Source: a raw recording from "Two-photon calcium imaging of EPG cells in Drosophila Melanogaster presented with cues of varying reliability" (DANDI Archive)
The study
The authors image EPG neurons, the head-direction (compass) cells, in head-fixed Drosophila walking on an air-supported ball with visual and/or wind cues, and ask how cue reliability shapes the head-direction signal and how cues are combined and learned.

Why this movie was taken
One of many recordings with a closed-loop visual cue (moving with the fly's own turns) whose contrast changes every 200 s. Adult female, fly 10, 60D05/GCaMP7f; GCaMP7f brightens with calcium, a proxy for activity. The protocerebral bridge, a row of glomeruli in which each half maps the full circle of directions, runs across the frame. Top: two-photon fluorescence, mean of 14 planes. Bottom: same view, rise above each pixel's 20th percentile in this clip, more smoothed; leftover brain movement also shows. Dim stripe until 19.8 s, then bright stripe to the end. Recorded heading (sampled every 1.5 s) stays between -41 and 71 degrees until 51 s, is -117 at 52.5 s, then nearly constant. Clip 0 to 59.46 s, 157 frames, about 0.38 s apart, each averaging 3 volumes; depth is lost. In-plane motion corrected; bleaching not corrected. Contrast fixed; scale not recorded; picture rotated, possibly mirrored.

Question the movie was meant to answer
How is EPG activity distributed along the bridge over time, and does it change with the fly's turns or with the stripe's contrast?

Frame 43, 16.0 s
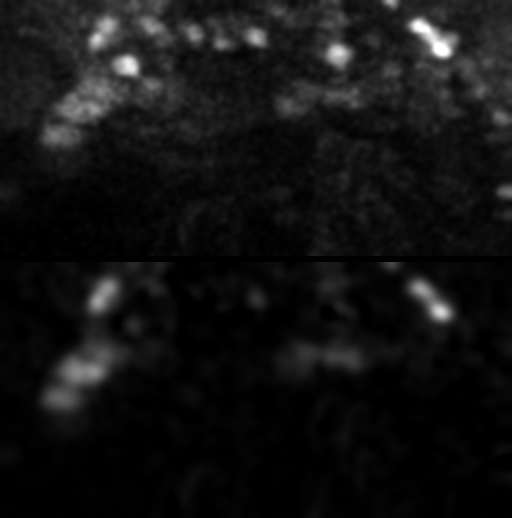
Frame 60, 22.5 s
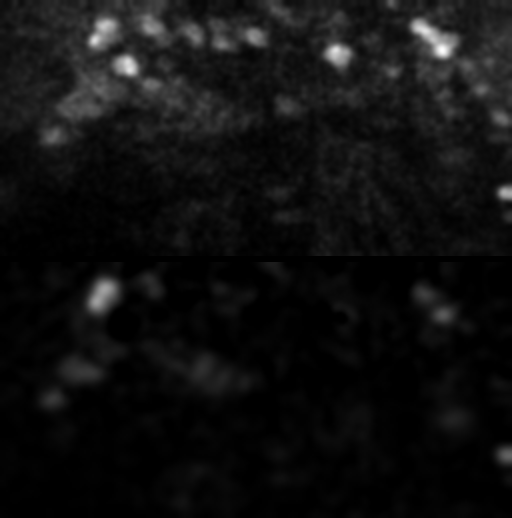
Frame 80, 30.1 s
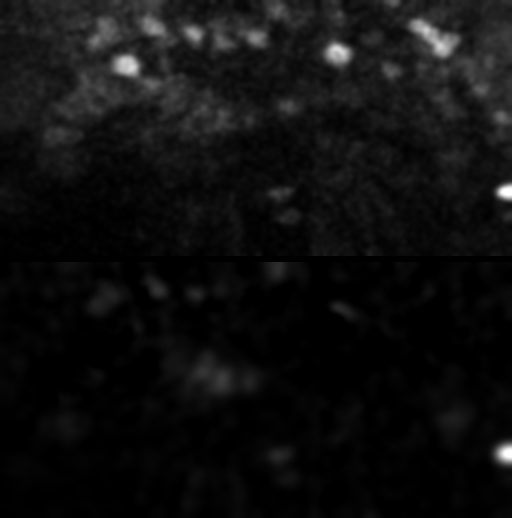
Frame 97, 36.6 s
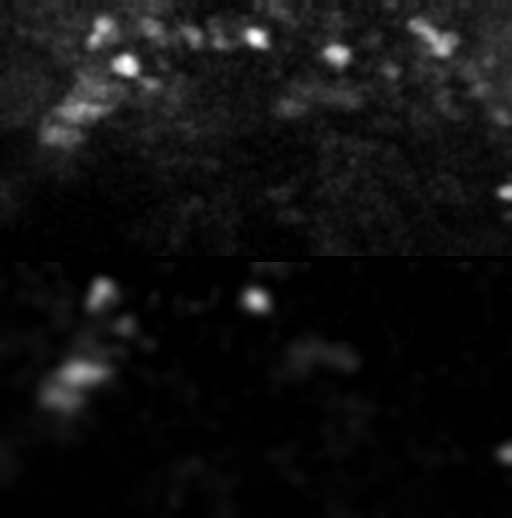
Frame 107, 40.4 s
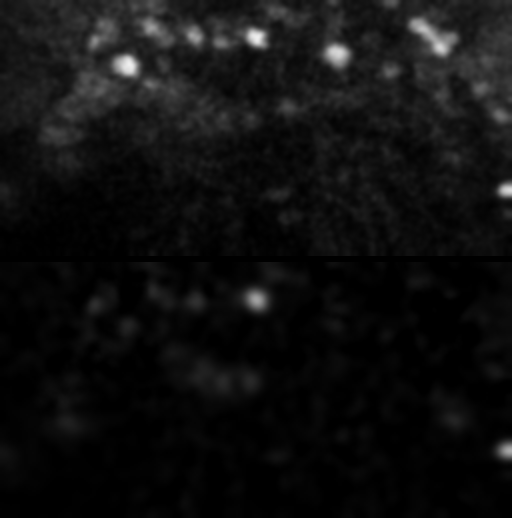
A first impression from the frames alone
The bump's misalignment with heading is a temporary excursion: close to the original alignment by about 36 s, and the final position also fits it. Seen: under the dim stripe the outermost glomerulus of the stronger half leads at headings of about 40 to 68 degrees, its inward neighbours near 0, and the middle zone at -41. From 24 to about 30 s the inner glomeruli lead although heading is only 9 to 27. By 36.6 s (16 degrees at 36 s) the peak is again just inward of the outermost glomerulus, and after the late turn to -117 it lies farther inward than at -41, in the expected order. Inference: the compass may have lost and then recovered a stored mapping instead of adopting a new anchor set by the bright stripe. This qualifies my earlier statement that alignment wandered until the late sweep. Crossings at 38.5 to 43.5 and 49.2 s show that recovery is imperfect, and the reduced gain makes extrapolation to -117 loose.

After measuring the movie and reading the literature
Compass slips, wavers, then returns near old alignment
About two and a half seconds after a dim stripe turned bright, one fly's compass signal jumped roughly 100 degrees away from its usual relation to heading, wavered in and out for half a minute, and ended close to where it began, which random wandering could also produce.

The deciding tests cannot be run on this clip: stripe position, full-rate heading and this fly's other switches are missing. The one available test of memory, comparison with random wandering, did not favour it.

What is seen, in one event: the compass bump comes out of register with heading and ends near its old alignment. The return is not at 36 s, as the first reader wrote.

I traced activity along the bridge and read one angle from both halves, which differ by less than 45 degrees in 94% of frames. Under the dim stripe the bump follows heading with a scatter of 18 degrees. From about two seconds after brightening, activity in the outer left glomeruli fades while the inner left and outermost right glomeruli rise, and between 22.1 and 22.5 s the offset goes from 13 to 101 degrees. Because the left half wraps, the "inner" place continues from the outer end, so the excursion is about 110 degrees. It lasts 10 s and is present at 7 of 7 logged headings, so turns between samples do not explain it. A different cell body brightens while an untuned one stays flat, against focus drift. Plane and time averaging may make a fast slide look like a cross-fade, but are very unlikely to make a 10 s shift in both halves.

At 36-38 s the offset is still 48 degrees. It grows to 78, reaches the old alignment at 44 and 47-49 s, leaves again at 50-51.5 s, and after the large turn rests at 23 degrees, or 0-32 with other map lengths.

Does this mean a stored map was recovered? A random walk made from the movie's own steps ends as near in 12-17% of runs. Out-and-back offsets occur in darkness in 2 of 2 bright-to-dark flies, where no cue can recall the bump. Neither of the two other dim-to-bright flies shows a comparable excursion, so brightening does not regularly cause it. Memory is neither shown nor excluded.

My preferred account is a loosely anchored bump that jumped and wavered. After the switch, offset is larger when the bump is weaker. Against this, the bump is strong but displaced at 50 s, weak but nearer alignment at 46 s, and the dim epoch has no frames at the same phase for a fair comparison. The source also reports stronger bumps with brighter cues on average. Weakness as the cause is therefore untested. Two fixed alignments are not supported, since one broad cluster fits better.

The source summarises offset by block. The nearest opened work, in mice, links low activity to drift and shows reversion after brief cue rotation; in flies a stripe alignment is usually recalled after darkness. This adds one example of a known kind.

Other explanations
1. Lost then recovered stored mapping (first reader; about 20%). For: re-entries at 44, 47-49 and 52 s, final offset inside the dim spread. Against: 36 s is not a recovery, departures recur, chance return 12-17%, only 20 s of baseline. The chance test fails to exclude wandering; it does not exclude memory.
2. Two competing anchors (about 10%). For: two lobes for 2-4 frames. Against: after 22 s one broad distribution fits offsets better than two (BIC 1032 v 1039; thinned 260 v 267).
3. Stripe displaced relative to the ball at the switch (about 5%). Stripe position is not recorded here. Against: late by about 2 s and not kept.
4. Unlogged fast turns: rejected for 22-32 s (7 of 7 samples displaced).
5. Projection, averaging or display. The 14-plane mean and three-volume averaging blur depth and about 0.38 s, and could make a fast slide look like a cross-fade; they could alter lobe brightness. They are very unlikely to create a 10 s shift in both halves with a different soma active. Brain movement is visible near 49-50 s, so that episode is less secure. The 60 s excerpt hides the earlier offset history and is the main limit.
6. Wrong map period: changes the size (80-129 deg), not the existence.

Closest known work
Nearest: PMC10060160, Ajabi et al. 2023, mouse thalamus (opened, passages): resets and drift of offset, more drift when network gain falls in darkness, and return to baseline orientation after brief (20 s) but not longer exposure to a rotated cue. Same: departure, low activity, return. Differs: mouse, imposed cue rotation, many events. Left as new here: only that one fly showed such a departure shortly after a stripe brightened.
PMC12321575 (source, opened in part): offset variability by brightness, about 30 s re-stabilisation after cue shifts; block averages, no such single event found.
PMC12724720, octopamine preprint, fly (opened, passages): bump-cue offset recalled after 6 min of darkness in most flies, a few remap; no brightness switch.
PMC11349202, PMC13450861 (not opened, abstracts only): models of anchoring and uncertainty.

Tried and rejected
Map period and shift scan (existence stable). Lag scan (best at zero). Turns between samples (rejected). Focus drift or bleaching (control soma flat). Gain above 1 (phase v heading r 0.14 at 22-32 s). Two-cluster offset (one cluster preferred). Came out against the stored-map reading: chance return not excluded at five block sizes; the null assumes unbiased steps. Came out against weak-bump-causes-slip: strong bump with large offset at 49.9-51.5 s, no amplitude-offset relation in the dim epoch, no dim frames at matched phase. Not testable here: stripe position, walking speed, full-rate heading, depth, earlier blocks.

